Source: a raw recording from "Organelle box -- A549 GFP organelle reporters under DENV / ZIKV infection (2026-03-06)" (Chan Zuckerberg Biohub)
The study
Live A549 human lung adenocarcinoma cells, each well carrying one GFP-tagged organelle marker, were imaged in 3D every 6 h on a spinning-disk confocal in two uninfected wells, a dengue-infected well and a Zika-infected well. For this marker there are 9 dengue, 9 Zika and 16 uninfected fields; fields of one well may overlap and are not independent replicates.

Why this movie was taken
It is one field of the dengue well (C2), collected as part of this survey and not chosen for what it shows. Left panel: GFP-tagged TOMM70 (mitochondrial outer membrane), a maximum projection that may not span the cells' whole depth, shown with gamma 0.7 and fixed contrast; the brightest parts can saturate. Right panel: the same field in label-free phase, reconstructed from brightfield, one plane. 0.353 µm per pixel. Four frames, at 0, 6, 12 and 18 h after the first; filming began a few hours after virus was added, exact delay and dose not given. No channel reports which cells are infected. Cells can move, divide or detach unseen between frames. Bleaching, drift and focus are uncorrected.

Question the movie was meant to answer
Do the distribution, shape or brightness of the mitochondrial marker, or the cells' number and appearance, change over 18 h in a dengue-infected well, and is any change distinguishable from uninfected wells?

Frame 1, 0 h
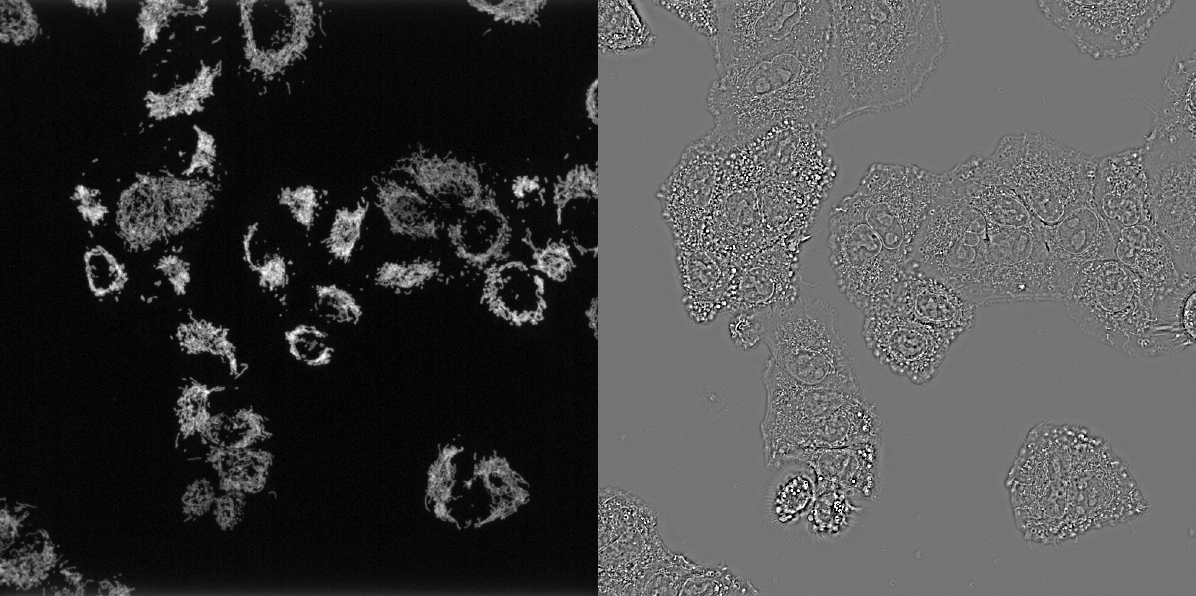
These A549 epithelial cells carry GFP on TOMM70, an outer-membrane receptor that takes chaperone-bound precursor proteins for mitochondrial import and, in other work, links MAVS to antiviral signalling (PMC7583919). The marker therefore outlines a network shaped by fusion, fission and transport along microtubules. Dengue virus replicates on ER membranes, which touch mitochondria. Earlier studies report both elongation, when the virus restrains DRP1-driven fission (PMC12469820), and mitofusin cleavage with impaired fusion, the latter in A549 cells (PMC4696832), so the direction of any change here is open. The experiment asks whether the network or the cells change over 18 h.

A few hours after virus was added, the cells sit in spread, cohesive islands covering about half the substrate, and most nuclei look intact. Their mitochondria are mostly threadlike and packed near the nucleus: some cells ring it completely, others gather the network to one side. Two adjoining cells in one island and a cluster of about three in the next spread a dimmer, looser mesh. Only scattered short pieces lie farther out, so the networks are not broadly fragmented. Several cells are rich in refractile granules, possibly lipid droplets or vesicles. Two small rounded cells at the end of one island, and another cut off at the far side, may be dividing, poorly attached or stressed. With no infection reporter, this variety cannot be assigned to dengue; it is the baseline for later frames.

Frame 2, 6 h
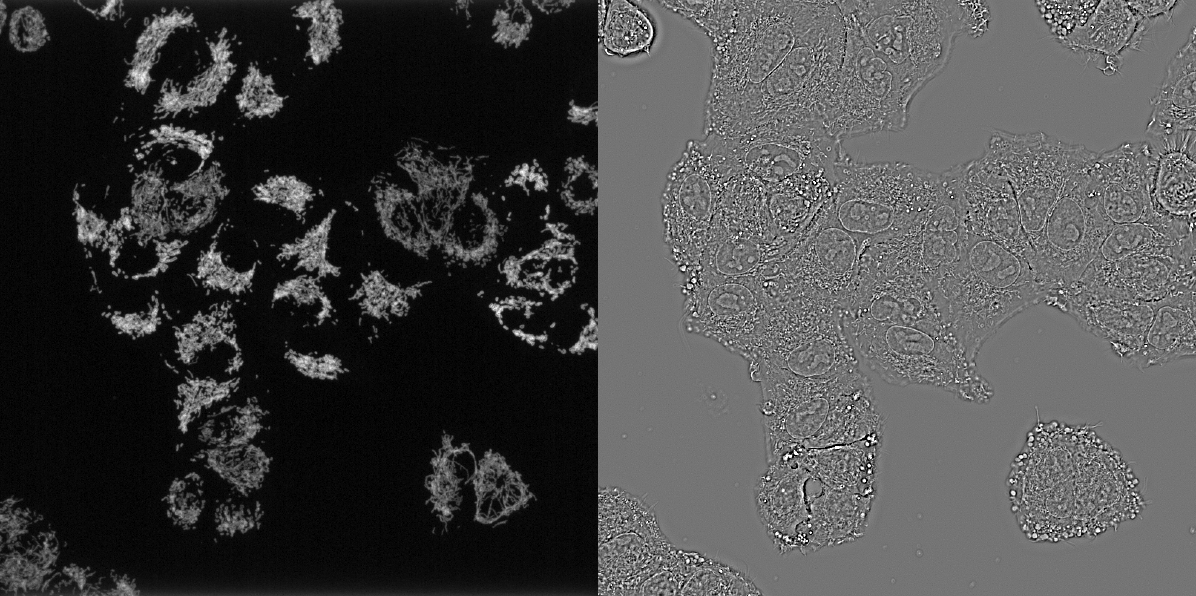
The cells are still adhering, spreading and migrating: the granular island and its neighbour have closed the gap between them and now form one flat, continuous sheet, and cell cover has risen from about 51 to 58% of the field. Granules in that island are sparser and nuclei clearer, probably because the cells have thinned, though a shift in focal plane could contribute. The two small rounded cells at the island's end have flattened, with a boundary between them, which favours recent division or late attachment over dying cells. Elsewhere two cells are now rounded, one at the far side with retraction fibres and one alone in a corner of the field; each may be in mitosis or losing adhesion.

Mitochondria have rearranged with the cells. Many networks now lie as crescents beside the nucleus, and several cells carry shorter, thicker rods, while the dim, fine mesh persists and one cell of the isolated pair shows long, curving threads. Fission and elongation are thus both plausible in different cells, with no shared shift, and summed TOMM70 signal has risen about 9%, roughly in step with cell cover. Nothing here is specific to dengue: in uninfected fields of the same survey the cells spread and cover gaps at a similar pace.

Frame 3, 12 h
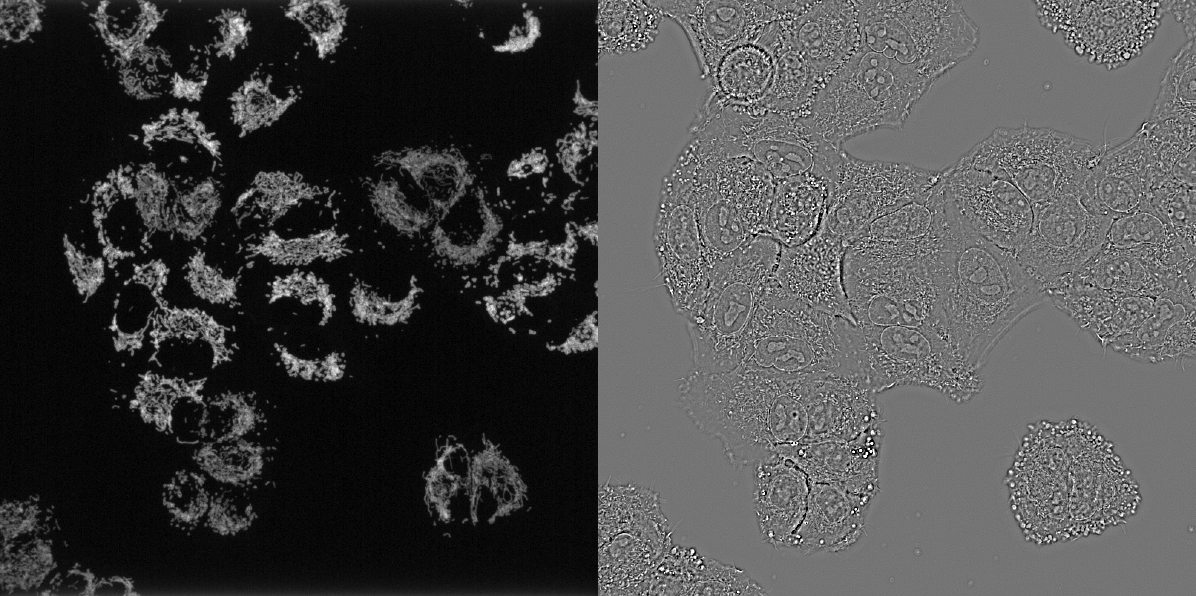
The cells keep remodelling a still-adherent sheet: one edge has pushed a thin lamella onto open substrate, while two cells within it have rounded into compact, sharply bordered bodies. The outer one is nearly spherical, and its mitochondria are dim, short pieces dispersed through the cell, unlike the bright packed networks this group held at 6 h. Mitotic cells are known to cut up and scatter their mitochondria for inheritance (PMC8595210), so entry into mitosis fits; contraction with loosening adhesion remains possible because chromosomes are not visible. The inner one, in the place of one of the dim-mesh cells, keeps a dim network. The far-side and corner cells that were rounded at 6 h are no longer seen, and flat cells occupy their places. That fits respreading or division, but detachment is not excluded.

Mitochondria again follow each cell's shape. Several networks are opener, with shorter rods and beads around the nucleus, suggesting somewhat more fission or less fusion there. A neighbouring cell instead aligns its tubules in a long parallel bundle beside its nucleus, probably along microtubules. The dim, fine meshes persist, arguing against collective fragmentation, and summed TOMM70 signal is still rising. Infection could contribute to the shorter forms, but so could cell cycle, crowding or stress, so uninfected wells must decide.

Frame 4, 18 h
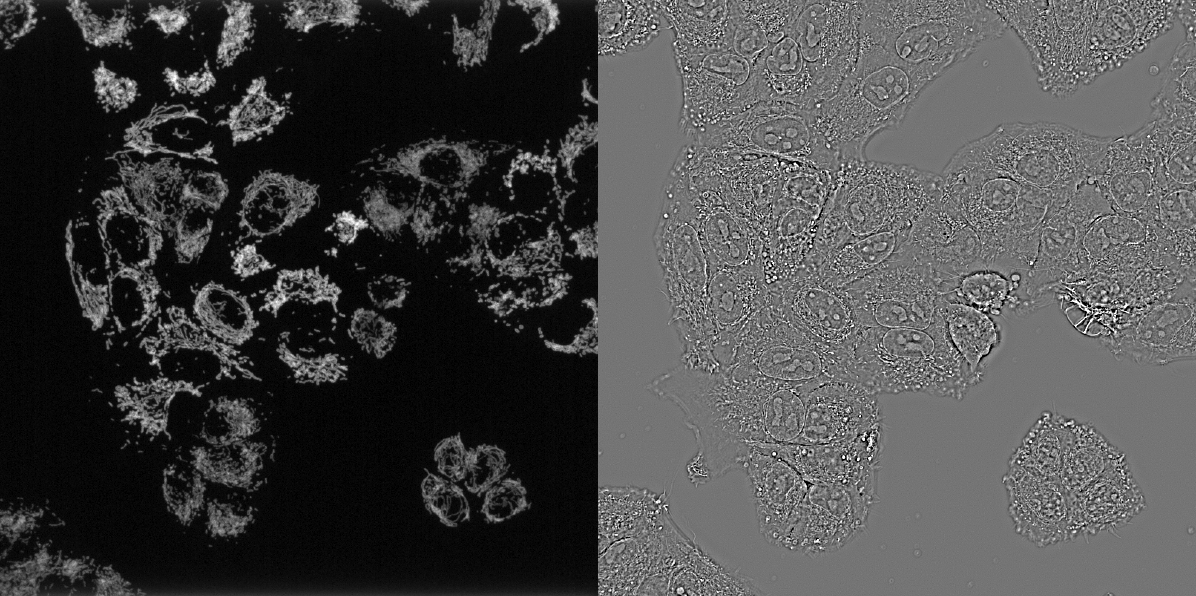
The cells are proliferating as well as remodelling. The isolated pair has become four compact cells, each with its own small network of long tubules, so both probably divided; the group's area (about 1,850 µm²) and summed TOMM70 signal changed by under 5%, as expected if the existing mitochondria were shared out. Where two cells had rounded at 12 h, flat cells now lie: bright packed networks have replaced the dim, scattered pieces of the outer one, and two small dim neighbours the inner one. This makes mitosis the likelier explanation for that rounding. The cell with the parallel bundle has also probably divided: in its place two smaller nuclei each have a compact, dense clump, with nearly equal TOMM70 that together almost matches the bundle. A broad, spread cell at the island's inner edge has given way to two compact, refractile bodies with small blebs beside them. Each keeps a dim rounded network, so they are probably daughters still respreading, though lost adhesion is not excluded; similar pairs in an uninfected field had given way to flat cells 6 h later. A nearby cell has large clear compartments at its edge, vacuoles or blebs of unknown cause.

Several networks now form long tubules encircling the nucleus, so the shorter forms of 12 h did not progress to general fragmentation. This suggests fusion again outweighs fission in those cells, though others keep short rods. Summed TOMM70 is about 20% above 0 h, but slightly lower per area of cell as the sheet spreads. Elongation can accompany dengue infection, but also the cell cycle or spreading.

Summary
TOMM70 sits on the mitochondrial outer membrane, so its GFP traces a network that fusion, fission and microtubule transport continually reshape as cells spread, move and divide. At 0 h the A549 cells formed separate, cohesive islands with mostly threadlike, perinuclear mitochondria. By 6 h they had spread and joined two islands into a flat sheet, and many networks had become crescents beside the nucleus; some cells held shorter, thicker rods while others kept long threads. At 12 h two cells in the sheet had rounded, one with dim, scattered mitochondria, an edge had advanced, and several networks looked more open and beaded. By 18 h flat cells had replaced the rounded ones, an isolated pair had become four cells and a cell with bundled tubules had probably divided, so proliferation continued. Long tubules then encircled several nuclei, while other cells kept short rods. Dengue virus is known to replicate on ER membranes that contact mitochondria, but no step of infection is visible here, and infected cells cannot be identified.

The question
Partly. Mitochondrial distribution and shape changed, but cells differed throughout, with no shared, lasting shift toward fragmentation or elongation. Free mitochondrial ends per unit network length rose slightly to 12 h and eased by 18 h (8.6, 9.5, 9.7, 9.1 per 100 pixels); the long-tubule cells score about 5 and the most beaded about 12. Three uninfected fields scored 8.0 to 9.4, so shape is not clearly distinguishable. Cells spread and multiplied without widespread rounding or loss: cover rose from 51 to 70% here and from 47–66 to 64–89% in those uninfected fields, which also show rounded cells and refractile pairs. Summed TOMM70 signal rose 20% here and 25 and 32% in two other fields of the dengue well, against 38 to 51% in the uninfected ones. That smaller rise may reflect slower growth or crowding rather than the marker, because signal per cell area changed inconsistently (−12, 0 and +4% in dengue; −2, 0 and +12% uninfected). One dengue well, possibly overlapping fields and no infection reporter mean no difference can be attributed to virus.

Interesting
1. The isolated pair became four cells between 12 and 18 h, yet the group's area grew only about 3% and its summed TOMM70 stayed nearly constant. They may be sisters with matched cell-cycle timing. I am fairly sure both divided, but their nuclei are hard to resolve, and I am unsure that they are sisters or synchronous to within hours. Imaging every 10 minutes with a chromatin and FUCCI reporter, from the previous division, would test this.

2. Two clusters of adjoining cells kept a dim, fine TOMM70 mesh beside brighter neighbours, and when one of these cells rounded and apparently divided, both small successors were dim too. This favours lower reporter expression inherited within a clone, though a different mitochondrial state, thickness or focus may contribute. By contrast, a rounded cell at 12 h was dim in a previously bright group, and bright networks lay there at 18 h, so that dimming was probably mitotic and temporary. Lineage tracking, a second mitochondrial marker and TOMM70 antibody staining would separate these.

3. At 18 h one cell at the sheet's edge carried clear, sharply bounded compartments up to about 5 µm across, beside short, beaded mitochondria that were already present there at 12 h. They could be macropinosomes, swollen endolysosomes or ER, or blebs of a retracting edge. I am confident of the compartments, but one phase plane cannot identify them or link them to dengue; I saw none as large in three uninfected fields, which is too few to count. Dextran uptake, LAMP1 and ER markers, viral NS3 staining and a wider count would test it.

